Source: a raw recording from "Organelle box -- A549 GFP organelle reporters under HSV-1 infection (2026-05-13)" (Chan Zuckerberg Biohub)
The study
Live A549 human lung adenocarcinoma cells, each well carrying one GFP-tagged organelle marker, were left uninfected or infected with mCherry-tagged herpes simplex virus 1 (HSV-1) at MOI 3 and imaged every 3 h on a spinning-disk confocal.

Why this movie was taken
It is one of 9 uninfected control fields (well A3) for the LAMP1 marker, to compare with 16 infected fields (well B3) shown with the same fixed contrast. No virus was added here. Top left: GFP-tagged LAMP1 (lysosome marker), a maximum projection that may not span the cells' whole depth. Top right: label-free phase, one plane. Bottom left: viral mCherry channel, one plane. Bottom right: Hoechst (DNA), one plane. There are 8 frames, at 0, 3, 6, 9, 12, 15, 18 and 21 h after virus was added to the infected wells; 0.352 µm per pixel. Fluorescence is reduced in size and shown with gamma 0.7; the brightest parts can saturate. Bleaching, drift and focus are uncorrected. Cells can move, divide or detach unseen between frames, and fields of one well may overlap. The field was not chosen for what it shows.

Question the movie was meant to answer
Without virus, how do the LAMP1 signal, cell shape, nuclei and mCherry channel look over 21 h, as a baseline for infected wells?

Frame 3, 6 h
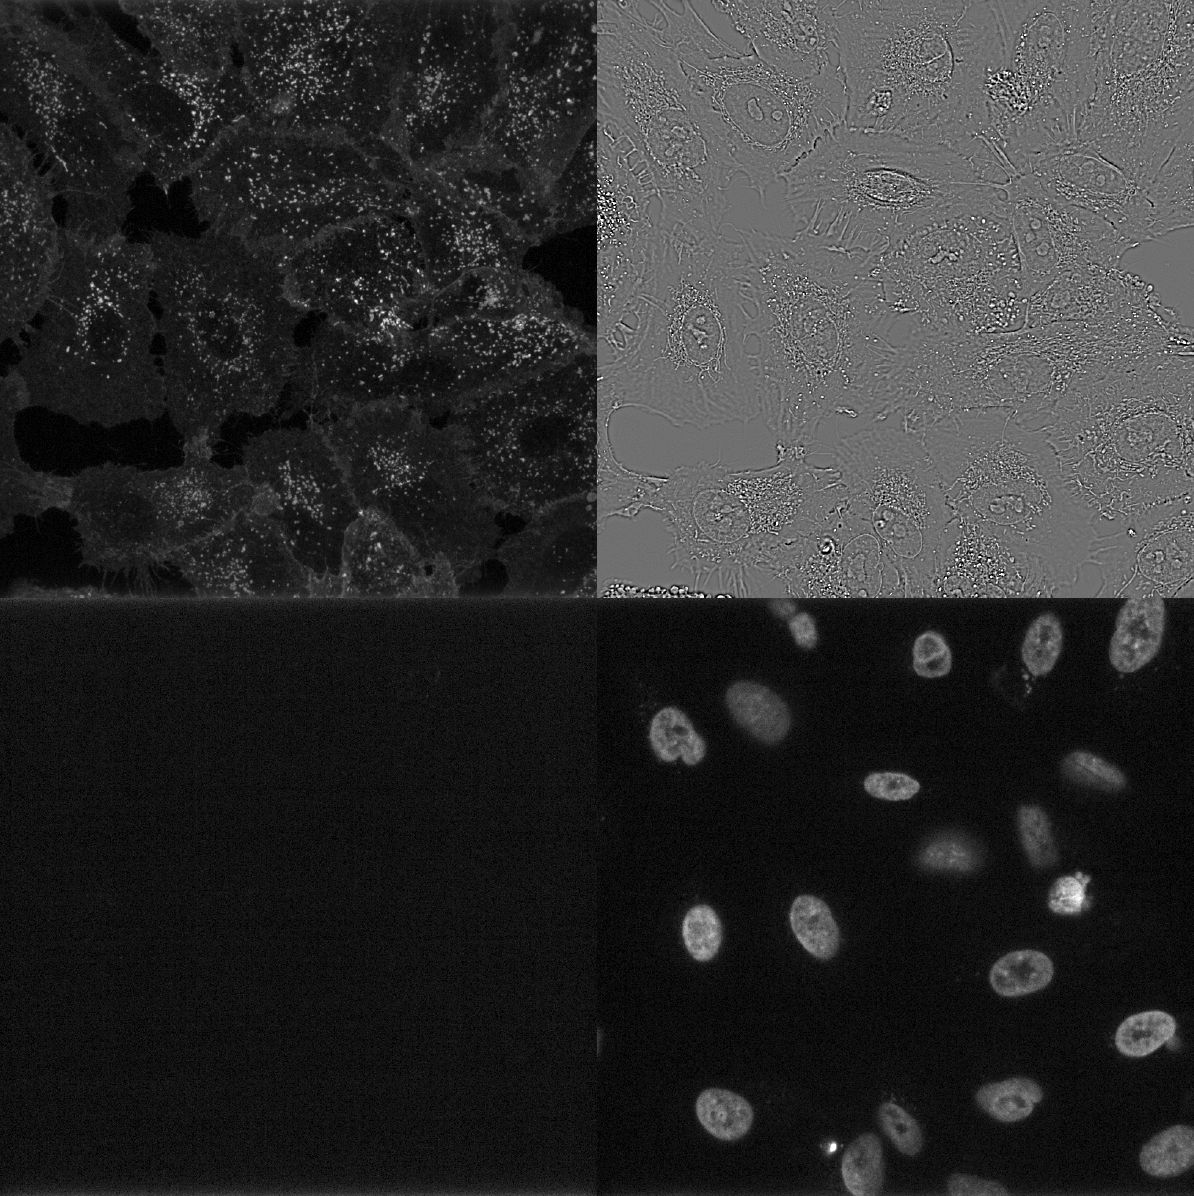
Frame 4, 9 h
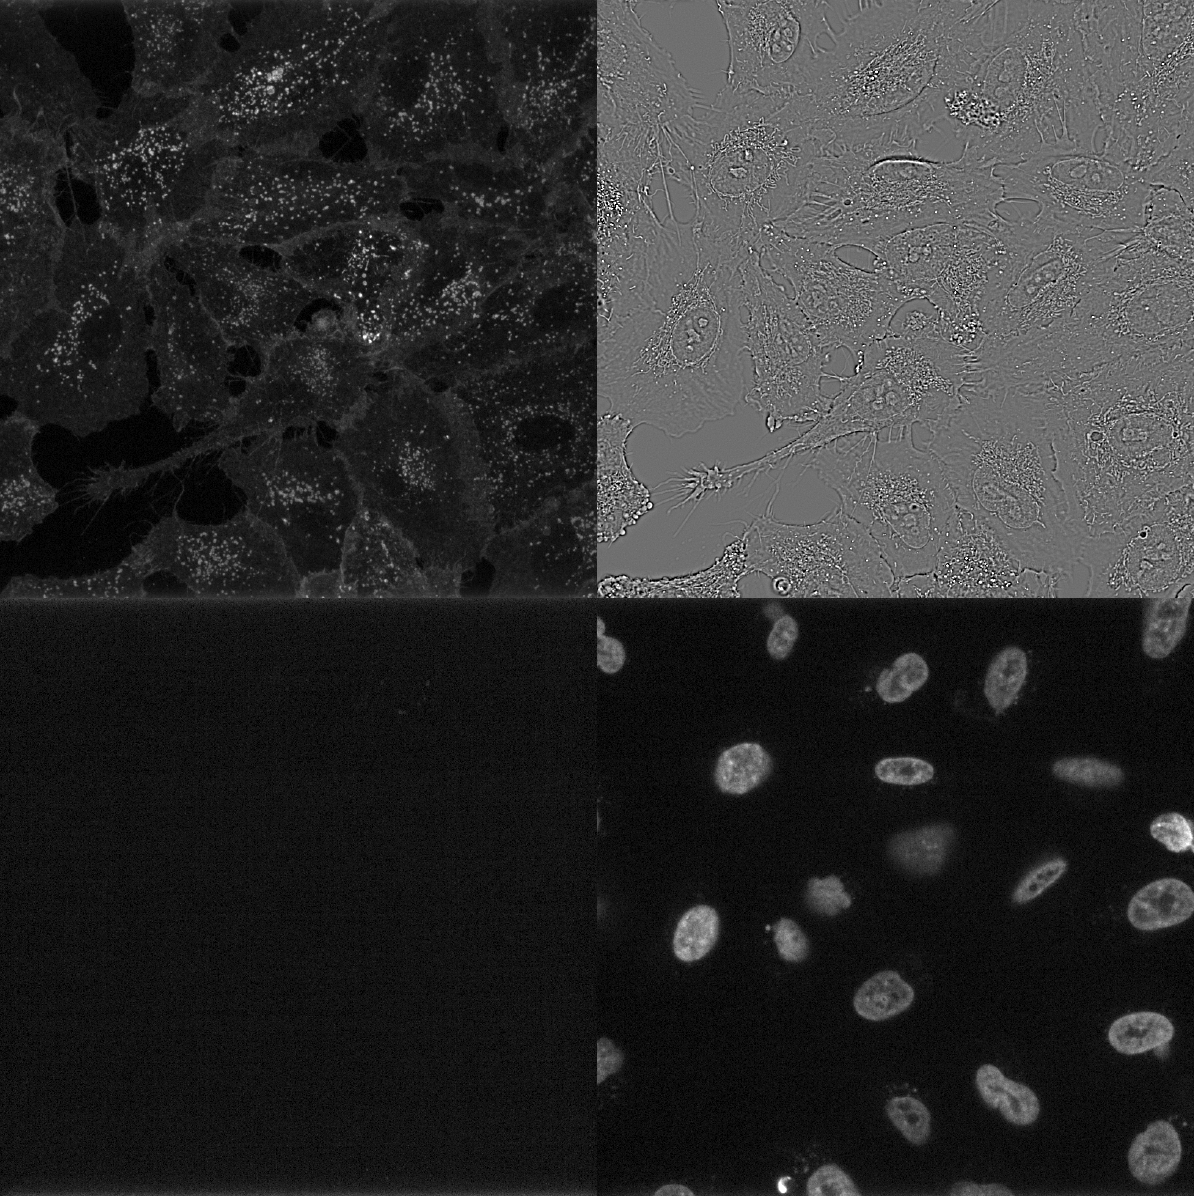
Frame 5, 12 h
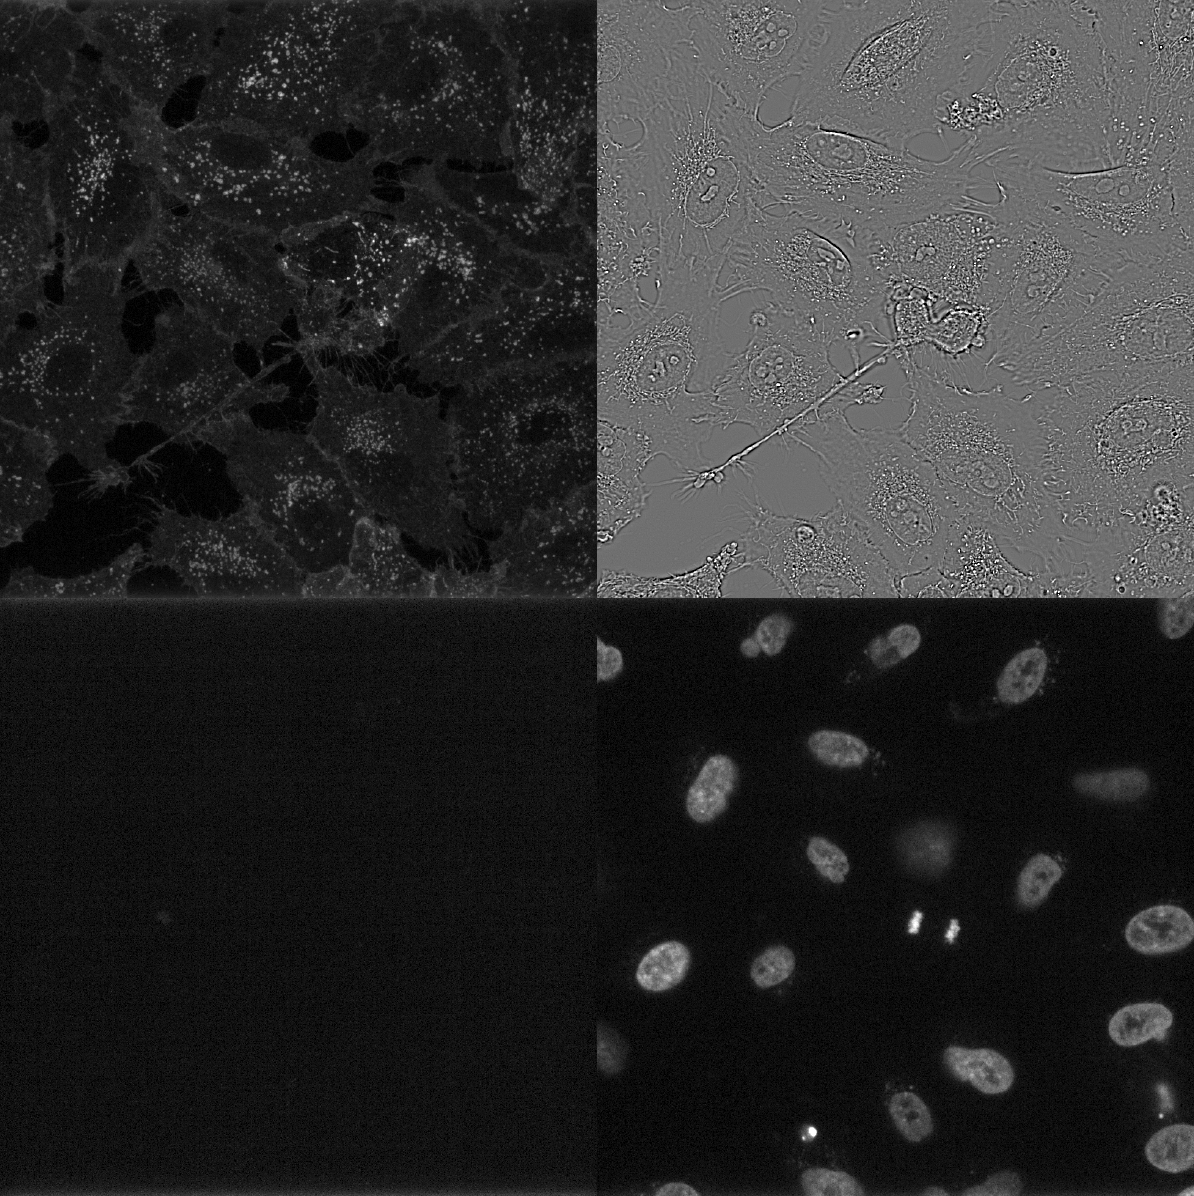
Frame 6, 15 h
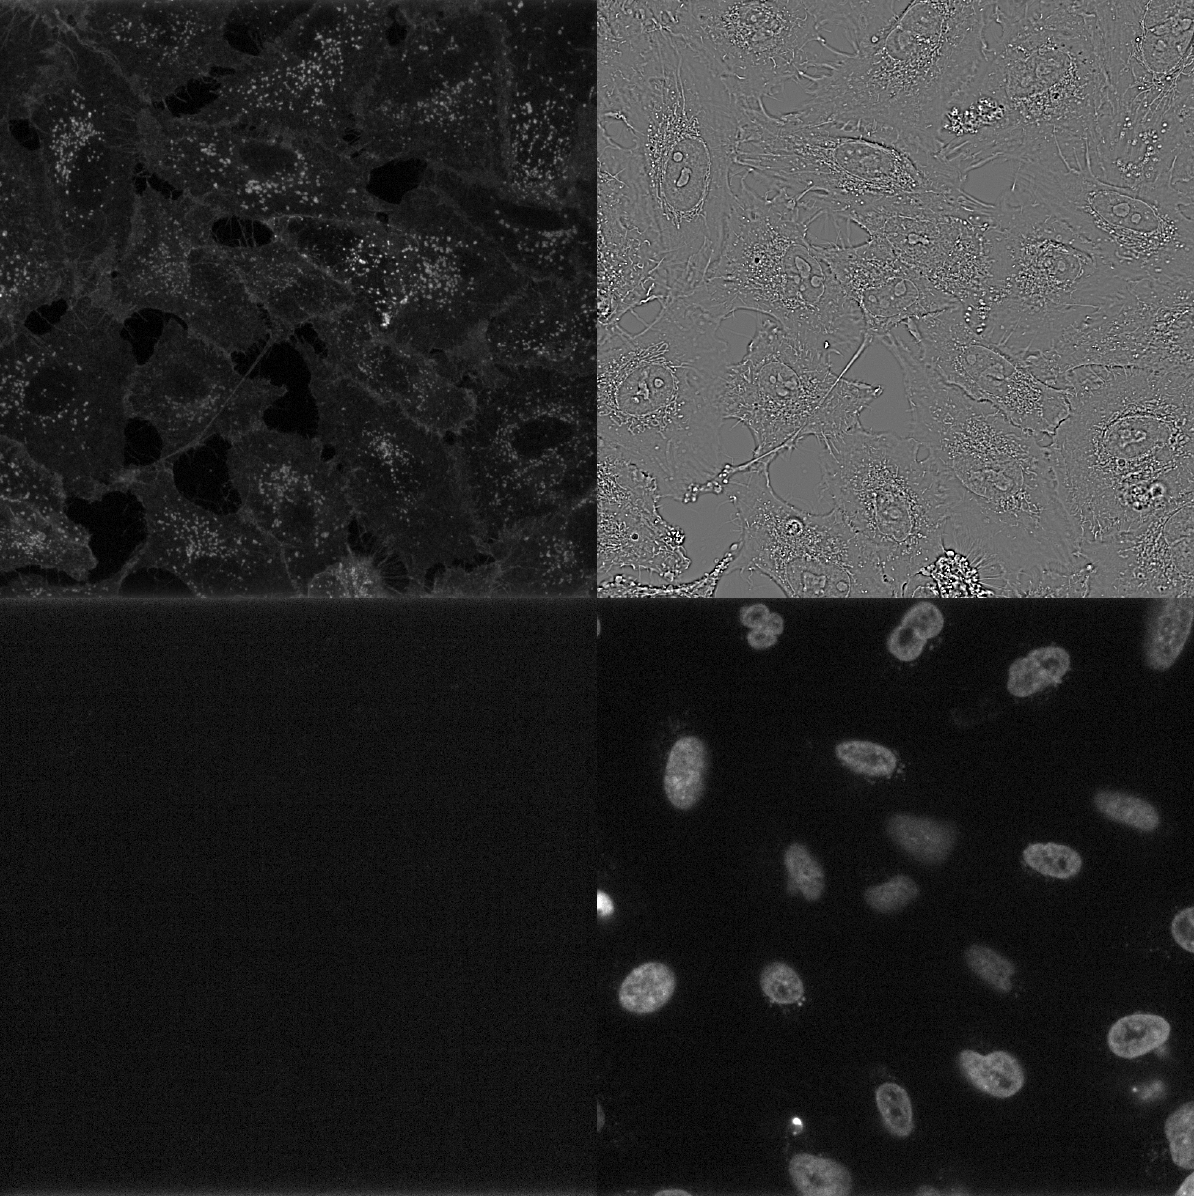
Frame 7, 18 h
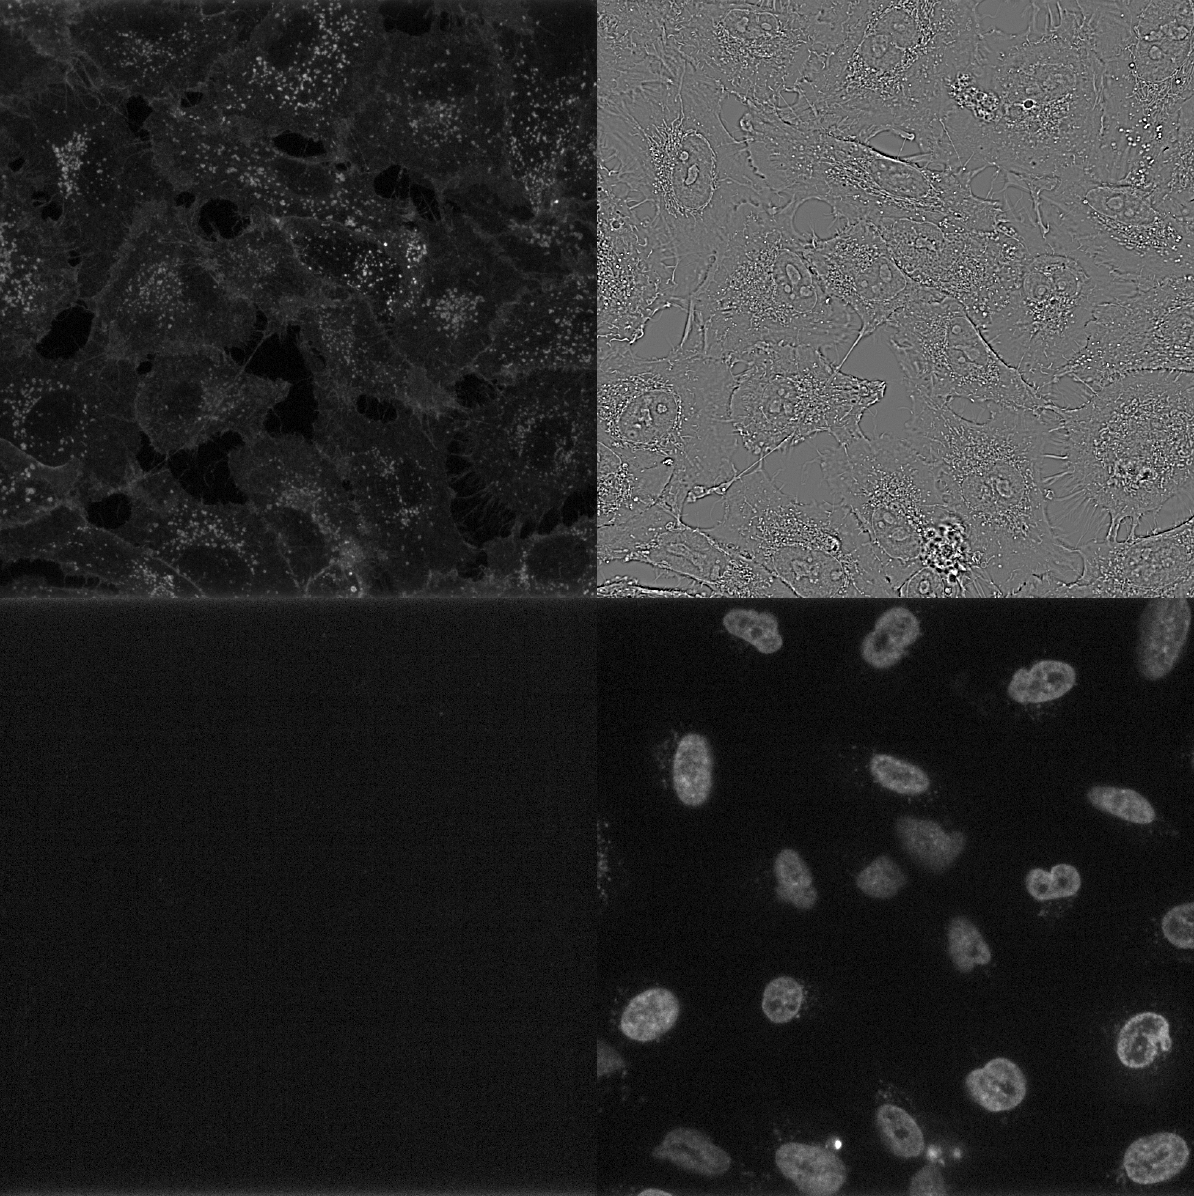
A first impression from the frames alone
Cytoplasmic Hoechst specks build up in LAMP1 compartments of uninfected cells, more in some cells than others. Frames: faint specks outside nuclei are scarce at first and form partial halos around several nuclei by 15-21 h. The summary counted about 5-17 in the first three frames and about 80 at 21 h, coinciding with LAMP1 puncta here and in three other controls. Knowledge: Hoechst is weakly basic, and such dyes can collect in acidic lumens. Inference: live dye is probably trapped progressively in lysosomes. The specks are uneven between cells, so lysosome acidity, age or cargo may differ. DNA delivered by autophagy or nucleophagy is a more interesting alternative, because lobed and budding nuclei are common here. In infected wells the specks could be mistaken for cytoplasmic viral DNA.

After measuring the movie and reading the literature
More DNA-dye specks sit on lysosomes later
In uninfected lung cancer cells filmed for 21 hours, faint dots in the DNA-dye channel become more common around nuclei and mostly sit on lysosomes, but whether trapped dye, natural glow, DNA or a shift of the imaged plane causes this is untested.

First, what speaks against the finding. Accumulation within a cell was not shown: among 12 nuclei followed and in focus both early and late, 7 gained specks and 5 lost them (p = 0.62). The focus-matched trend in the main field alone is weak. A set of lysosomes picked by mCherry-channel spots showed no Hoechst rise, though that marker is poor. The decisive tests (unstained cells, bafilomycin, anti-DNA stain, a Hoechst z-stack) cannot be run.

What is seen is a population change. Around sharp nuclei in four control fields of one well, at least one speck was found in 18 of 35 cells at 0-3 h and 42 of 45 at 18-21 h; at least three in 3 of 35 and 24 of 45. All four fields rise, unevenly in time. The raw main-field count, 17 to 100, exaggerates this because the first two frames are blurred.

The specks are mostly lysosomal: 459 of 653 late specks (70%) lie on the brightest LAMP1 signal, against about 16% when shifted, and 161 of 236 early ones do too. GFP fades while Hoechst rises, so GFP leakage is excluded. The GFP maximum projection could add chance overlap, which the shifts control. It cannot reveal depth: Hoechst is one plane, and flattening cells or moving lysosomes could bring more of them into it even when nuclei look equally sharp. Cells differ more than counting noise allows (0 to 17 specks at 21 h), but why is untested.

I infer retained dye as the likeliest cause, at about 50%. Hoechst is basic, yet multiply protonated Hoechst at membranes is dim. The strongest rival is autofluorescence: Hoechst-positive lysosomes have a slight mCherry-channel excess without virus, absent from Hoechst-negative ones and not explained by DNA-bound Hoechst. Across LAMP1 spots this grows in 2 of 4 fields while GFP falls, but per speck it does not follow Hoechst brightness. DNA in lysosomes is possible (about 10%); lobed nuclei have no clear excess.

Infected fields show similar specks, with an uncorrected early difference at 3 h that cannot be separated from well effects.

The nearest opened papers give Hoechst's pH behaviour (PMC7674423) and LAMP1-associated DNA in old fibroblasts (PMC6413746). What remains new is small: a time course in one control well. Its practical value is a caution: perinuclear Hoechst specks occur here without virus and need not be viral DNA.

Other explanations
1. Lysosomal autofluorescence, natural or induced by light or dye, about 22%. For: Hoechst-positive LAMP1 spots carry a small mCherry-channel excess (0.67-1.02 grey) where Hoechst-negative ones have -0.01 to 0.12; it is present where GFP is weak (0.45 and 0.52 sd); DNA-bound Hoechst does not give it in proportion; over all LAMP1 spots it rises in 2 of 4 fields (A3_2 0.086 to 0.220, p = 0.002; A3_6 0.078 to 0.173, p = 0.02) while GFP falls, and is flat in 2 of 4. Against: per speck it does not track Hoechst brightness (rho -0.07 and 0.01). In-plane GFP bleed may contribute (1.5-1.7 sd on brightest GFP), as may red-shifted dye.
2. Plane sampling: cells flatten, or lysosomes move toward the single Hoechst plane, about 15%. For: focus-matched nuclear area grows from 2102 to 2542 px; linked cells do not clearly rise. Against: nuclear sharpness is matched and the rise persists in a tight band. Sharp nuclei do not prove matched lysosome depth.
3. DNA delivered to lysosomes (nucleophagy, autophagy, engulfed debris), about 10%. For: LAMP1 location; LAMP1-associated extranuclear DNA is known in old fibroblasts. Against: lobed nuclei show no clear excess (2.97 vs 2.61, p = 0.60). Not excluded.
4. Mitochondrial DNA or mycoplasma, about 3%: LAMP1 overlap argues against either as the main source; about 30% of specks lie off bright LAMP1, and neither was stained.

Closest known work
Nearest for the mechanism: PMC7674423 (opened by passages). Same dye; its basic groups and pH-dependent membrane fluorescence; bacteria and liposomes, not lysosomes of human cells. 
Nearest for the picture: PMC6413746 (opened by passages). Extranuclear DNA colocalises with LC3 and LAMP1 in old MRC5 cells; dsDNA stain, no live time course, not A549. 
What is left as new: a population-level time course of Hoechst-channel specks on LAMP1 structures in live A549 cells, from one control well. 
Not opened (search openings only): PMC7290590 and PMC4359223, weak-base drugs in lysosomes; PMC4246133, UV-converted Hoechst 33258 emitting green. 
Searched inside, no relevant passage: PMC11468280, PMC6123973.

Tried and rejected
Raw counts as sole evidence: rejected, focus improves in the main field. GFP leakage into Hoechst: rejected. Nuclear Hoechst intensity, edge sharpness and area as reasons for cell-to-cell differences: no correlation (rho -0.11, 0.03, 0.12); LAMP1 signal weak (rho 0.25, p = 0.01). Nuclear lobing: no association. mCherry-channel spots as an independent marker of in-plane lysosomes: uninformative, 48-87 positives against 12-40 negatives per time; among them Hoechst did not rise (13% to 12% Hoechst-positive; LAMP1 subset 35% of 48 to 29% of 38, p = 0.43), which does not support build-up. Linked-nucleus test: no significant rise, 7 of 12. My earlier statement that the mCherry excess does not grow was too strong and is withdrawn.
Processing: gamma 0.7 and gain make dim specks more visible but contrast is fixed over time; the GFP maximum projection can create chance overlaps and hides depth, which shifted controls address for chance only; Hoechst is one plane, so depth changes could produce part of the rise. No averaging over time was applied to the movie.

